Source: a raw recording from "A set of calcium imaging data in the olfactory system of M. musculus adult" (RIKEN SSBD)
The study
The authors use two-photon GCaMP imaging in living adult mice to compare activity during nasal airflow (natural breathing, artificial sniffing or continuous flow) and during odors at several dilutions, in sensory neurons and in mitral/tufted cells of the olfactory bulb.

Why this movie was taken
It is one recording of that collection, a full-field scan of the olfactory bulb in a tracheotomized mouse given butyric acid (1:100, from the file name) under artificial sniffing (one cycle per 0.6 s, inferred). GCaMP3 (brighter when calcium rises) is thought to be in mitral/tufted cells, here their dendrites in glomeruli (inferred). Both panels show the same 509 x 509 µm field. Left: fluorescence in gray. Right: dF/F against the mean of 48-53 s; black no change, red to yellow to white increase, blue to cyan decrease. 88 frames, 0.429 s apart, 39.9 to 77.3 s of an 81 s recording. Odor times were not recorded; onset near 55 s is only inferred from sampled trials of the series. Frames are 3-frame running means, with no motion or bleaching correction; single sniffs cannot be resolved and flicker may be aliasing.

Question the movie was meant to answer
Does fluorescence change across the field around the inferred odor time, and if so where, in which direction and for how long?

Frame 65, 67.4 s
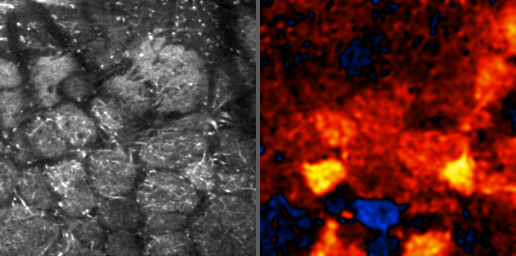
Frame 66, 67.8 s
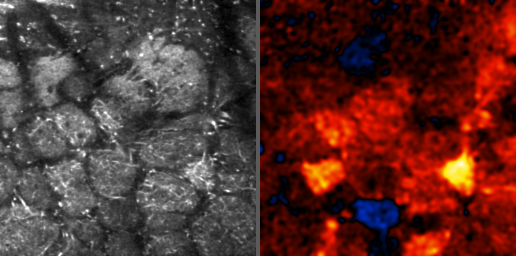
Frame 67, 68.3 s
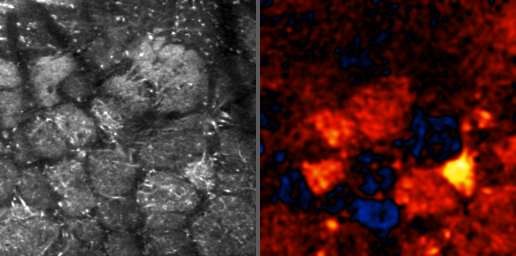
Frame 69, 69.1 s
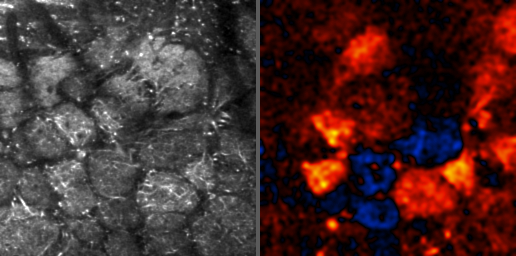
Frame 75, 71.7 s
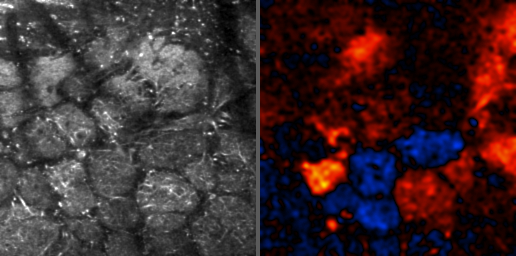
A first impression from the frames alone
The offset looks like two network events about 1.3 s apart, not one decay. Seen: at 67.4-67.8 s the strong responders collapse while the oval and both lower corner glomeruli rise. From 68.3 to 68.7 s a different set changes: the on-off glomerulus switches on, the leading glomerulus regains calcium and the edge glomeruli begin to recover, while the central and elongated ones become clearly low and the corner overshoot fades. Inference: a first step could be loss of odor input and a second could be a return of airflow or residual odor, or slow inhibition ending. A shared second step would explain both the rebound and the on-off rise, which the notes treat separately.

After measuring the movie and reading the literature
Four glomeruli dip and recover after odor stops
When butyric acid apparently stops, 4 of 20 measured bulb regions drop and then partly recover within about a second, and a fifth that was quiet during odor starts up in the same period, in all three trials in one field.

Two things that would make this finding strong are missing. No odor, valve or flow trace exists, so the cause is untested; and the later changes do not share a tight time or a fixed order, so 'two network events 1.3 s apart' is not established.

What is seen is narrower. I undid the three-frame averaging, and the recovered scans carry the alias of the 0.6 s artificial sniff. Near frame 66.5-67 strong responders fall while the lower corners, oval and blue regions rise. The central and elongated glomeruli fall here too, contrary to the first reader's grouping.

Then 5 of 20 measured regions differ. Compared with the same sniff phase seven frames later, with no fitting, they lie below every control window in 3 of 3 trials. Four of them (leading, upper edge, top edge, lower edge) drop from their odor level and partly recover. The fifth, on-off, was already quiet during odor and starts late. Fifteen regions do not pass. The gap-dip map repeats between trials (r 0.83-0.92) and forms four patches; matched shams reach 0.32 in baseline and post periods and 0.49 during odor. Half-recovery follows collapse by a median 0.48-0.85 s, with single regions at 0.2-1.25 s. Recovery is latest in trial 4 for 4 of 5 regions, as is the collapse, but the lower edge is last in one trial and first in another.

Averaging smears steps and slow sampling aliases sniffs, so averaged frames alone could mislead. The same-phase test, un-averaging and shams make an artefact unlikely. Percentages are not calibrated, since detector offset is not subtracted.

On cause, evidence is mixed. Later activity is sniff-modulated. In the upper and top edge regions it peaks near the odor phase and over 200 ms from the plain-air phase, which suggests residual inhaled odor. The on-off region also leaves its air phase, but its odor modulation is too weak to compare. Against residual odor, the leading region lies closer to its weak air phase and the lower edge matches neither. Airflow seems to continue, but this is clear in only 1 of 8 regions tested. I favour residual odor plus brief after-suppression at about 45%; a second delivery change and a purely neural off-response remain live.

The nearest paper opened, PMC13066794, already reports lasting inverted off-patterns and rebound in mouse mitral/tufted glomeruli. What is left is the short dip and sniff-modulated recovery, not seen in the passages read, in one field, one animal and one odor. The source paper was not found; the record does not mention offset. A photoionization trace, valve logs and an air-only series would decide.

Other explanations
1. Two changes in odor delivery, such as purge then residual or leaked odor (about 25%). For: 4 of 5 ROIs recover latest in the trial with the latest collapse. Against: spread of 1.0-2.4 frames, changing order, and 15 of 20 ROIs without such a recovery. Cannot be excluded without valve or odor logs.
2. Neural off-response alone: after-suppression, release or rebound (about 22%). For: corner, oval and blue ROIs rise as strong ones fall; leading and lower edge take phases unlike odor. Against: 2 of 5 ROIs keep the odor phase.
3. Airflow pause and return (about 6%). Against: the air-phase oscillation persists through frames 64-70 in one little-responding ROI (r 0.99, 0.91, 0.64; best or second of 14 phase shifts; a plainer test gave 0.86, 0.87, 0.66). But this is clear in 1 of 8 tested ROIs: blue is intermediate (rank 2-3), and central, elongated, diffuse, oval and both corners are inconclusive or contrary because they change level then. So it is unlikely, not excluded.
4. Averaging, aliasing, row-scan or display artefact (about 2%). The running mean can smear one step over 3 frames and aliasing can fake a single-frame dip. Neither explains a dip that survives un-averaging, same-phase comparison and shams, with glomerular shape in 3 trials.
5. One simple decay: rejected for the 4 dip-and-rise ROIs; adequate for several others.

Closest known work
PMC13066794 (passages opened), nearest: mitral/tufted glomerular imaging in mice with persistent, inverted OFF patterns, suppression after offset and rebound of suppressed glomeruli. It already covers the mixed-sign, lasting post-odor pattern. Left as new: the dip and sniff-modulated recovery within about 0.2-1.25 s in 4 of 20 ROIs; not seen in the passages read, and I did not read the whole paper.
PMC4219419 (passages opened): occasional mitral off-responses, none in almost 1000 tufted cell-odor pairs. No two-phase timing in passages read.
PMC3578271 (passages opened): OFF responses in juxtaglomerular cells; different cell class.
PMC6397952 (passages opened): mitral/tufted cells signal concentration decrements across sniffs; no dip then recovery in passages read.
PMC8059884 (passages opened): diverse glutamate input dynamics, including slow return after offset; suppression mostly follows input.
PMC4585128, PMC3610170, PMC5719977: abstracts only, not opened.

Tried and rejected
First ROIs were misplaced by label bars; discarded and redone. The pooled per-sniff table blurs offset because trial 4 seems to end odor about one sniff later; per-trial values used. My first sham interpolated while the real test extrapolated; redone with matched shams, where the odor-period sham still shows r up to 0.49 and one 45-tile patch at the late triangle, which was ramping. Left-B withdrawn as a dip (fails the fit-free test). My earlier statements of the same recovery order, of full silence, and of on-off matching its odor phase are withdrawn. The central ROI's collapse time and the trial-4 lower-edge recovery time are unreliable. ROIs are hand-placed and are not a census of glomeruli; the tile map is the check.

